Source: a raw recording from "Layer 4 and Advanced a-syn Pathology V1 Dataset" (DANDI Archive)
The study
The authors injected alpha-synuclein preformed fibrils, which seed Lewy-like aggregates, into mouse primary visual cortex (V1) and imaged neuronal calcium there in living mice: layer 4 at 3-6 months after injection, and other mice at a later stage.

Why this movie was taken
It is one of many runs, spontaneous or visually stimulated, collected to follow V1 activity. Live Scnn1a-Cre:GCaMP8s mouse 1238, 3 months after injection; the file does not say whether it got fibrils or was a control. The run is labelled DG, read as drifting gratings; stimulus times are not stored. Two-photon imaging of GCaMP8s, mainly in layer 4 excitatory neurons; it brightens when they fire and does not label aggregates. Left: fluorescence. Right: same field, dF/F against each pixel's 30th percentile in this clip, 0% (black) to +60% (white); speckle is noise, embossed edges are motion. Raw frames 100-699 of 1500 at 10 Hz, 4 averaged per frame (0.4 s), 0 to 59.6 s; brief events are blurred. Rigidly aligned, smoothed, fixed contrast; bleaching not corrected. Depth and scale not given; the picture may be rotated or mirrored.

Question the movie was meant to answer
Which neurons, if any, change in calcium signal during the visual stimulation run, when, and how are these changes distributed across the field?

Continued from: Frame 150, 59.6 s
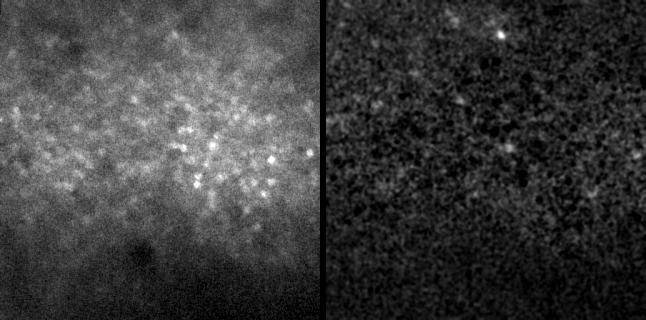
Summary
Layer 4 excitatory neurons combine thalamic and recurrent drive; firing admits calcium, brightening GCaMP8s. Here the network alternated between near-silence and brief activity of small, changing sets of neurons. Two distant somata were active at 0 s, and others joined by 1.6 s. At least five separated somata brightened nearly together by 19.6 s, and most stayed raised to 21.2 s. A central soma, indistinct for the first 12 s, became one of the brightest cells by 21 s and held its calcium high from about 28.4 s, outlasting its surroundings at 30.8 s. An upper-central soma switched on at 41.6 s and remained visible at 46.8 s, when an upper left-hand and a right-edge soma were also active. These three brightened again around 49 s. A compact group followed at 53.2–53.6 s, two brief flashes at 54.8 s, and a soma near the top at 59.6 s. The diffuse signal was high for the first 4 s, then rose about fourteen more times, usually for 0.4–2.5 s. Most rises came without loss of image detail, and somata gained little contrast while their surroundings brightened, so shared neuropil calcium explains them better than focus. Motion clearly blurred the tissue only around 2–4, 19–20, 46 and 59.6 s. Most dark dF/F spots mark quiet cells.

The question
The movie answers partly. It shows which neurons change and when: mostly scattered somata, active for about one to several seconds, beside quiet neighbours. The strongest cases outlast the diffuse signal: the group at 19.6–21.2 s, the central soma at 30.8 s, and the three separated cells at 46.8 s. The group at 53.2–53.6 s is more compact. The diffuse signal, and a minority of somata measured against their surroundings, follow a cycle of 4.0 s. The same single-cell rhythm appears in three other grating runs examined, from this mouse and two others, but not in two spontaneous runs. Part of the activity is therefore probably visually evoked. Neuropil in mouse V1 layer 2/3 is known to respond to gratings more reliably than somata (PMC5519560). Without stimulus times, individual events cannot be sorted into evoked or spontaneous, and tuning cannot be assigned. Without treatment or aggregate labels, no alpha-synuclein effect can be inferred.

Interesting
1. The upper left-hand soma fires at about 17, 28–31, 37, 41.6, 46 and 49 s, sometimes with distant partners. This could mean shared tuning or a recurring ensemble. Confidence is high for recurrence, low for cause. Aligning traces to gratings would test it.

2. Many diffuse rises begin 3–5 s apart, around a 4 s cycle. The added light scales with local tissue brightness and is weaker inside a vessel, so uniform screen light leak is unlikely. Confidence is moderate that the cycle is stimulus-locked; arousal or running could add to it. Stimulus, pupil and running records would help.

3. The central soma's climb over tens of seconds is hidden by a within-clip baseline, which makes it look dark while quiet. The lower cell of the bright pair stays bright throughout, and may hold more indicator or have high tonic calcium. Confidence is moderate for the climb, low for the pair. Longer baselines, lifetime imaging and then aggregate staining could distinguish these.

